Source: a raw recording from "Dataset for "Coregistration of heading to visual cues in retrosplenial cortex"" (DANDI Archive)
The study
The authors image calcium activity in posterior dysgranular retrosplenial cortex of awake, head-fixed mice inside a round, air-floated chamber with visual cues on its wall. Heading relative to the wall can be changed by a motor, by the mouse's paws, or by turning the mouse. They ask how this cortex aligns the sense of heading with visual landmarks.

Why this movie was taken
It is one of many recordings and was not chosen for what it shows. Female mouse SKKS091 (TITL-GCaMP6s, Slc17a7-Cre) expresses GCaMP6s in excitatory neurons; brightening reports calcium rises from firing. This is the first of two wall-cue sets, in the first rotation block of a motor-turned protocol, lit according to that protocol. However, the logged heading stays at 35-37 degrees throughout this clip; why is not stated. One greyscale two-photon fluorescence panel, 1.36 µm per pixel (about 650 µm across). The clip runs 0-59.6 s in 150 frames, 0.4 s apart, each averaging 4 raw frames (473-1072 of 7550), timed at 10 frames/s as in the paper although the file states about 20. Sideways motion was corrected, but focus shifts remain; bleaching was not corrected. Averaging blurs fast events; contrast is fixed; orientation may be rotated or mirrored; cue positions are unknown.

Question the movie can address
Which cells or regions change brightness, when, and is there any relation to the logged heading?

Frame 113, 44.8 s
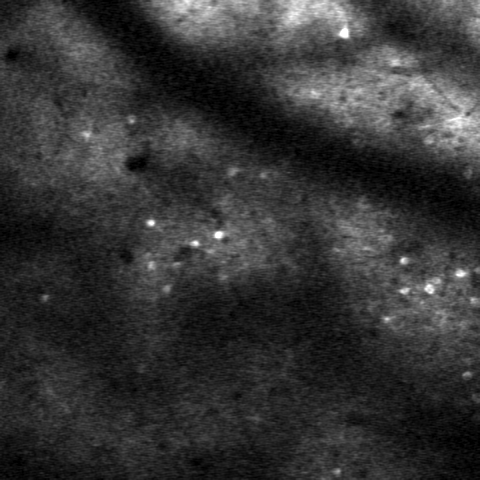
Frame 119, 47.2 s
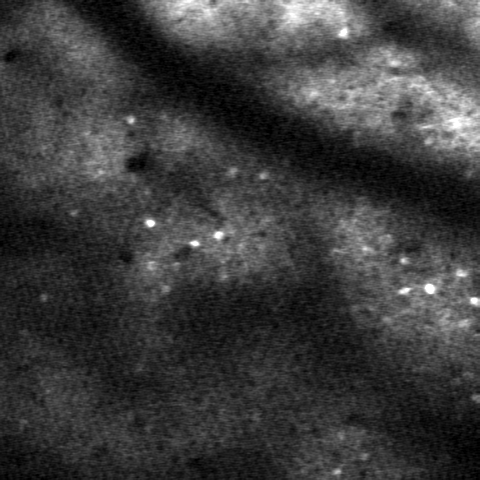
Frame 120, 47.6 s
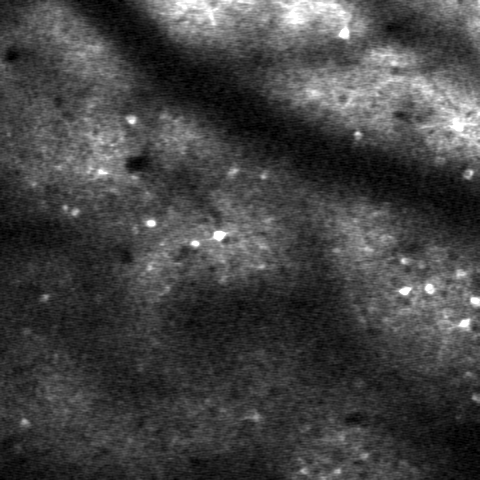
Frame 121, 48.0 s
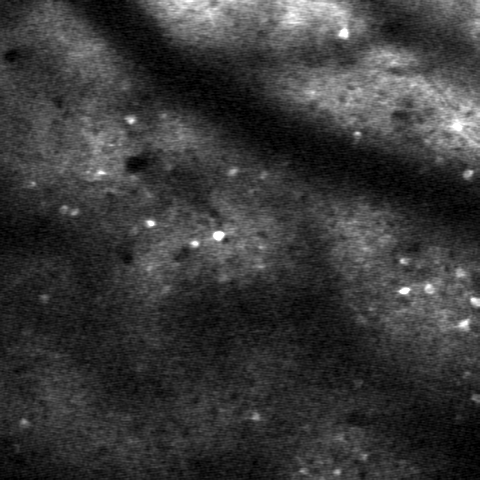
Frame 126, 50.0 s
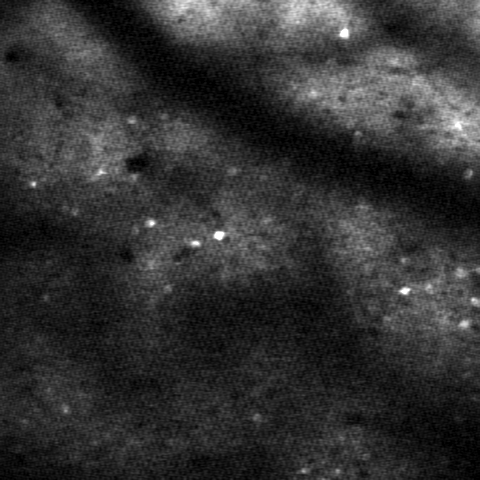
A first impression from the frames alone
Brief population-wide calcium rise with no logged turn. Seen: the neuropil rises at 47.2 s and peaks about a fifth above its earlier level at 47.6 s. It mostly falls back by 48.0 s, while recruited somata fade over about two seconds. The neuron that burst at 45.6 s dims through the event. The small dark spots keep their pattern and the vessel shadow brightens far less than the tissue. Known: GCaMP6s decays over roughly half a second or more, so lingering somata fit firing. Inference: an arousal, movement or sensory input arrived in the population independently of logged heading. An unlogged cue-light change, motor start or twitch could be the trigger. The neuropil falls fast enough that a small displacement probably adds to it.

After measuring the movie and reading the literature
Brief shared calcium flash, heading unchanged
Once in one minute of imaging a mouse's navigation cortex, the field brightened by about a fifth for under a second and 27 of 100 independently chosen cell-like spots rose together, 22 of them staying bright two seconds later; the cause was not recorded.

The cause of this event cannot be tested with what is here: there is no behavioural, lighting or motor record, no structural channel, and heading is constant throughout. What can be tested is whether cells really became active together.

They did, once. Tissue rises 12% then 21% in two successive 0.4 s frames at 47.2-47.6 s and is back to 6% in the next, against jitter of 2.7%, the only peak above five deviations. Of 100 cell-like spots chosen only from outside the event, 27 are up at 47.6 s; shuffling their onsets gives at most 12 in 99.9% of runs. Of those 27, 24 remain up a frame later and 22 two seconds later, when the surround has returned. Recruited spots lie in all quadrants. That persistence is what a laser fluctuation, a flash of light or a momentary shift cannot easily produce, so I take it as a brief joint calcium rise in a minority of cells.

Several measurements go the other way. The surround collapses faster than GCaMP6s normally decays and faster than the cells (27% against 71% after one frame). Dark spots become slightly shallower. The surround's spatial pattern resembles ordinary jitter. A 1.5-fold gain would itself create 11-20 false onsets of 100. The vessel shadow is no control, because the likely detector offset makes its relative rise similar to tissue. Electrical mesh noise at 40 s gives a comparable onset count (20 against 18 first onsets), so counts alone do not suffice. A focus change probably adds to the neuropil amplitude. The neuron that burst beforehand was clipped and dims mainly after the peak, not through it.

Averaging four raw frames cannot create persistence, but it hides sub-0.4 s order and any within-frame shift; the rigid shift already applied is not recorded, and the fixed contrast clipped bright cells. The excerpt is one minute, so frequency is unknown.

A right-to-left difference in neuropil timing is stable over five baselines, but it is one event, found post hoc, and single cells do not confirm it.

The sharp event repeats in 0 of 5 other movies; one, from the same mouse, has a slower rise after displacement. Co-activation of dorsal cortex with movement and arousal is known (PMC11136495), as are brief twitches engaging auditory cortex (PMC13326863). Epileptiform events (PMC5604087) look alike but recur every few seconds. The source passages read do not report it. What is left as new is one unexplained instance: ordinary, of low interest. Full-rate raw frames 945-960 and any behaviour video would decide the cause.

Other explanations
(a) Laser/detector gain or added light as sole cause: about 0.03. For: rise scales with baseline; jitter-like map; a x1.5 gain produces 11-20 false onsets of 100, and if black level is near 320 the local rise does reach 0.24-0.4. Against: x1.25 gives only 1-3; 24 of 27 cells persist after the field has returned; left and right timing differ.
(b) Focus shift as sole cause: about 0.06. For: fast neuropil return, dark spots 2.6 s.d. shallower at frame 119, several-micron z shifts known in awake mice (PMC7318612), no z measurement. Against: new cells persist after neuropil returns; 1-px shift gives 0-1 onsets; artificial sharpening or blurring gives 0-1 of 100, though neither simulates a true z shift. As a contributor to neuropil: about 0.4.
(c) Epileptiform event of GCaMP6 mice (PMC5604087): about 0.1. For: brief, >10%, widespread, seen occasionally in retrosplenial cortex. Against: those recur at 0.1-0.5 Hz (6-30 a minute) and are stereotyped; here one large event a minute; Slc17a7 lines 1/5 (Ai93), 0/7 (Ai95). This mouse's reporter (TITL2, Jax 031562 by the paper's Methods) was not in the rows I read.
(d) Ripple-linked retrosplenial activation (PMC7096182, opened): about 0.08, no hippocampal record.
(e) Scheduled light or rest switch: about 0.05. Event is about 95 s into the recording; blocks last 90-120 s, then 5 s rest, so not strictly excluded.

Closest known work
Nearest opened: PMC11136495, two-photon mesoscope, GCaMP6s excitatory cells across dorsal cortex in awake mice. Same: many cells co-vary, there with whisking, walking, twitch and arousal. Differs: behaviour recorded, no rotating chamber, I saw no single sub-second event described. Left as new here: only one unexplained instance in posterior dysgranular retrosplenial cortex at constant logged heading.
PMC13326863 (opened): brief whisks with whole-body twitches outside locomotion engage subsets of auditory cortex cells; other area.
PMC5604087 (opened): epileptiform calcium events; more frequent, other reporters.
PMC7318612 (opened): z-motion artefacts in awake imaging.
PMC7096182 (opened): ripple-linked activation strongest in retrosplenial cortex; widefield voltage/glutamate, not cells.
PMC7181800 (not opened, abstract): ripples in granular retrosplenial cortex.
PMC10082791 (opened): source; passages read do not report it.

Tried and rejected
Photon-transfer black level (122 raw) conflicted with increment extrapolation (300-350), so no offset-free vessel ratio is claimed. Jitter-map comparison indecisive: split-half 0.34 after removing baseline. Step-count statistic smeared over neighbouring frames. My first draft misread the burst neuron by one frame, and called the event frame the clip's highest first-onset frame: with independent ROIs frame 101 (mesh) has 20 first onsets against 18. First draft said x1.25 gain settles the gain rival; x1.5 gives 11-20 false onsets, so persistence is used instead. Left-right lead at the 56 s rise: r 0.67 but ratios unstable.

